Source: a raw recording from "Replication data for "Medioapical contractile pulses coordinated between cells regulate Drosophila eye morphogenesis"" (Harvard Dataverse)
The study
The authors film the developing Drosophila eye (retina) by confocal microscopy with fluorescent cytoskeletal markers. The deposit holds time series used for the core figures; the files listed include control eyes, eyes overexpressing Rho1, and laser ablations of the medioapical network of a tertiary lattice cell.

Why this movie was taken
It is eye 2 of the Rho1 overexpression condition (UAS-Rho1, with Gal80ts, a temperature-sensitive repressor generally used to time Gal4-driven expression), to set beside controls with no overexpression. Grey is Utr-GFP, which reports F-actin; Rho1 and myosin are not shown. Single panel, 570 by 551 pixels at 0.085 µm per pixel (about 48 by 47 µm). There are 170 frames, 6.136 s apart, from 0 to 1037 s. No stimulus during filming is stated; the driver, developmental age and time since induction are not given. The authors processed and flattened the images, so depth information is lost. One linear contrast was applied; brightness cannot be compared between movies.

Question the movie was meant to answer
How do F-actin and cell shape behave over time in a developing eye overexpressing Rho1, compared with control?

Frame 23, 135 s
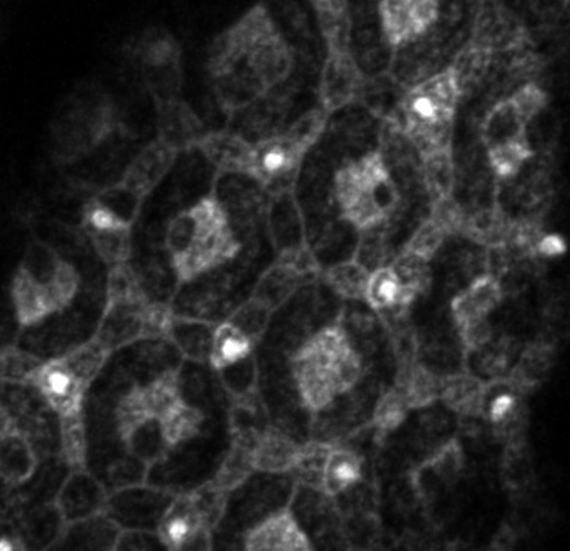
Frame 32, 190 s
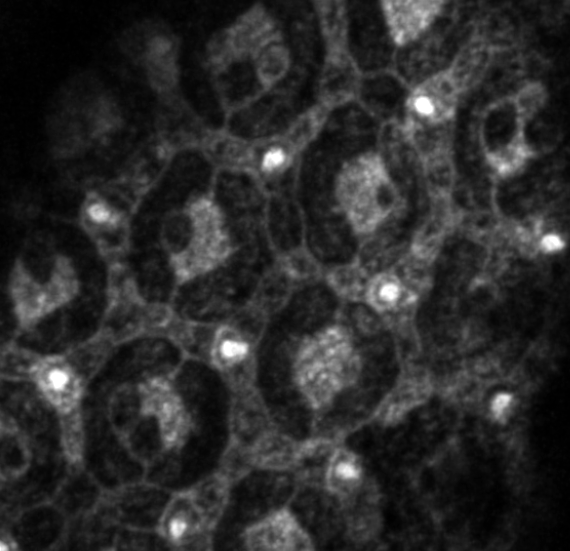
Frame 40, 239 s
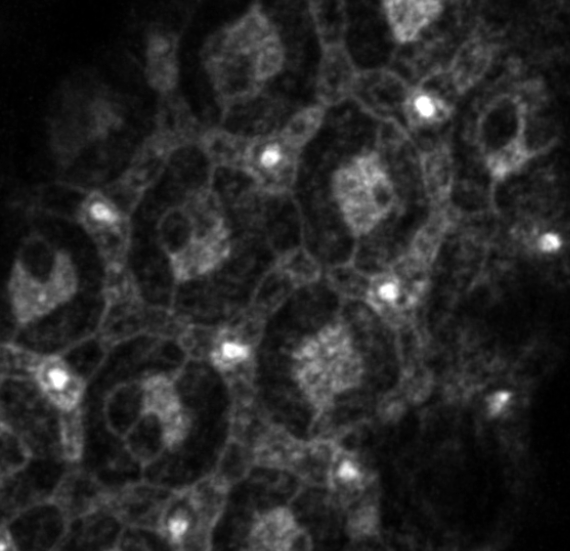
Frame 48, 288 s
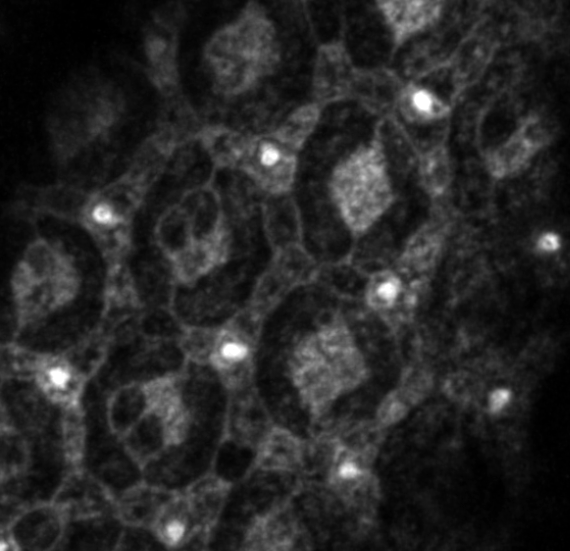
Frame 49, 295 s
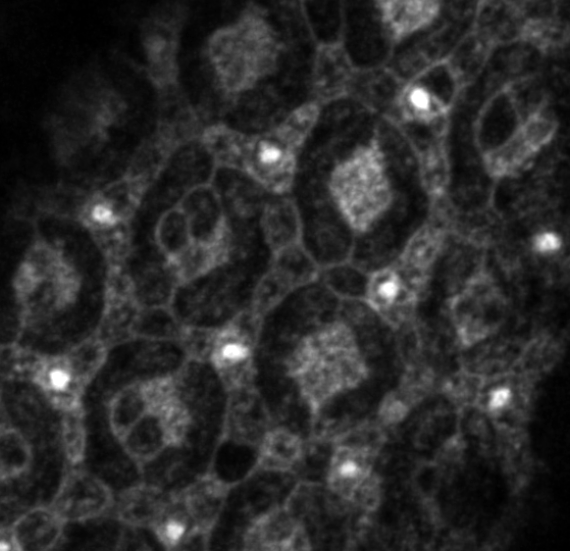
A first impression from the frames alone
Individual cone cells switch between mesh-filled and deeply empty apices, with widely different dwell times among touching cells. Seen: in the left-of-centre cluster the left cell stays actin-poor from about 120 to 890 s, the upper cell empties and largely refills within that time, and the lower-right cell is open only from about 368 to 497 s. The lower-left cluster opens pockets in three separate episodes. According to the summary's sampling, deep pockets recur in both Rho1 eyes and are nearly absent in the one control. Inference: excess Rho1 may make each cone's cortex unstable, with long dwells and fairly quick switches, instead of simply more contractile. Competition between neighbours, a threshold in Rho activity, or depletion of actin regulators are possible. The pockets are also reported in ablation eyes before the laser, so genotype or age may explain them.

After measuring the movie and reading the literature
Lens cells repeatedly lose and regain surface actin
In two fly eyes with extra Rho1, 10 of 11 measured clusters of lens-forming cone cells had single cells that lost the actin mesh on their outer face for about 2 to 8 minutes and then rebuilt it, but similar empty cells occur in eyes not labelled as having extra Rho1, so its role is untested.

The test that would tie this to Rho1, several age-matched controls with depth and a Rho reporter, cannot be run on this deposit, and the available evidence partly speaks against Rho1 being required.

What is seen is clear. In the Rho1 eyes single cone cells lose the F-actin mesh of their outer face, leaving a dark pocket with a thin rim, and later rebuild it. The first reader's times hold with small corrections: the left cell of the left-of-centre cluster is empty from about 120 to nearly 890 s with a partial rise near 430 s, and the lower-right cell is also open at the start and end. I counted 28 episodes in 10 of 11 in-focus clusters of two Rho1 eyes, and 3 in 3 of 12 control clusters.

Emptying takes a median 49 s, refilling 61 s, and uncensored openings last a median 196 s, range 98-472 s. So dwells outlast transitions, but 'switch between two states' is not shown: 5 of 28 opening sectors have two separated peaks, though one eye has a small second peak. In 22 of 28 episodes the far side of the cluster was free of pockets; in six it was not. I found no competition between neighbours, but the sectors mix cells.

Could the processing have made this? Noise, blur and the frame-49 jump could not. The flattening could, in part: if an apex domes out of the projected layer its cap would vanish, in both colours. Sharp rims and bright touching cells argue against that as the whole story, and whole-cluster focus loss was excluded, but doming stays open. Myosin was low in 4 of 4 pockets measured in the two-colour ablation eyes, as expected for loss of the contractile mesh. Outward movement of the rim was seen in only 6 of 10 rays with a capped measure.

The ablation eyes, not labelled as Rho1, have pockets in 5 of 5 assessable clusters in their first five frames, one of them marginal. The gap between Rho1 eyes and the single control may thus be age, background or imaging depth.

My reading is that cone cells run slow, asynchronous cycles of medial actomyosin loss and recovery, inferred, about 0.7. The nearest paper that I opened, PMC8180261, already reports pulsatile apical-medial myosin meshworks in cone cells, and the source paper's title concerns medioapical pulses, though it could not be read. What remains possibly new is the depth and minutes-long duration of single-cell F-actin loss, and, untested, its increase with Rho1.

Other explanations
1. Apical doming or z-displacement removes the cap from the flattened image. For: round pockets, curved tissue, whole clusters fading at the edges, z discarded; both colours would drop together. Against: rims and neighbours stay sharp, single cells open in in-focus clusters. Not excluded; about 0.25 as main cause, and it could follow from mesh loss.

2. Age, genotype background, preparation or imaging depth explains the control difference. For: pockets in 5 of 5 assessable ablation clusters; one control only; ages unknown; optics differ. Against: two Rho1 eyes agree. About 0.55.

3. Noise, blur or tracking. Against: degradation test, raw crops, repeat eye. Below 0.03.

4. Bistable Rho threshold per cell. For: dwells (median 196 s) exceed transitions (49 and 61 s); small second peak in eye3; two peaks in 5 of 28 sectors. Against: 23 of 28 sectors lack two peaks; one peak in eye2. Sectors mix cells, so the test is weak. About 0.15.

5. Competition between touching cells. Against: sectors within a cluster correlate positively (adjacent 0.32 and 0.25; between clusters -0.03), though sectors overlap cells and share a normaliser. About 0.1; not properly tested.

6. Depletion of actin regulators: no test possible here.

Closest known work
Nearest opened: PMC8180261 (passages). It reports pulsatile apical-medial MyoII meshworks in cone cells by live imaging, with no flow to the shrinking junction. Same: cell type, medial pulsing, no Rho1 excess. Left as new: near-complete F-actin loss in single cone cells lasting minutes, its timing, and any change with Rho1; only passages were read.
PMC10737437 (not openable): source paper; medioapical pulses of lattice cells per a check.
PMC12848579 (opened, passages): cites medial-apical pulsing in lattice and primary pigment cells.
PMC5443664 (opened, part of Results): MyoII at cone contacts and a weaker apical mesh; static patterns.
PMC3174941 (opened, passages): DRhoGEF2 overexpression lengthens contraction time of amnioserosa pulsations and raises F-actin and myosin. Same: Rho signalling alters pulse timing. Differs: tissue, and longer contraction, not longer empty phases.
PMC8908789: not openable.

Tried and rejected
Cluster-area segmentation: overlay showed the outline leaving out open pockets, so its correlations are unused. Rim radius: capped, no or little change in 4 of 10 Rho1 rays, and a control ray moved too. Two-state test: 5 of 28 sectors pass; eye3 has a small second peak, correcting my earlier 'no two-peak' wording. Neighbour anticorrelation: not found, sectors mix cells. Blur and noise: Rho1-control difference remains. Excluded clusters (eye2 R, TR, LR; eye3 a, b, h; control c) all trigger the detector; eye2 R, TR, LR show pockets by eye mixed with focus loss. Control events: b is a visible shallow opening near the upper field, d is an incomplete dimming at the right edge, l is small. Ablation clusters 'top' and 'bot' of eye 1 were dropped as the metric or focus failed, and the window there is a fixed disc that can take in pigment cell. Source paper not openable.

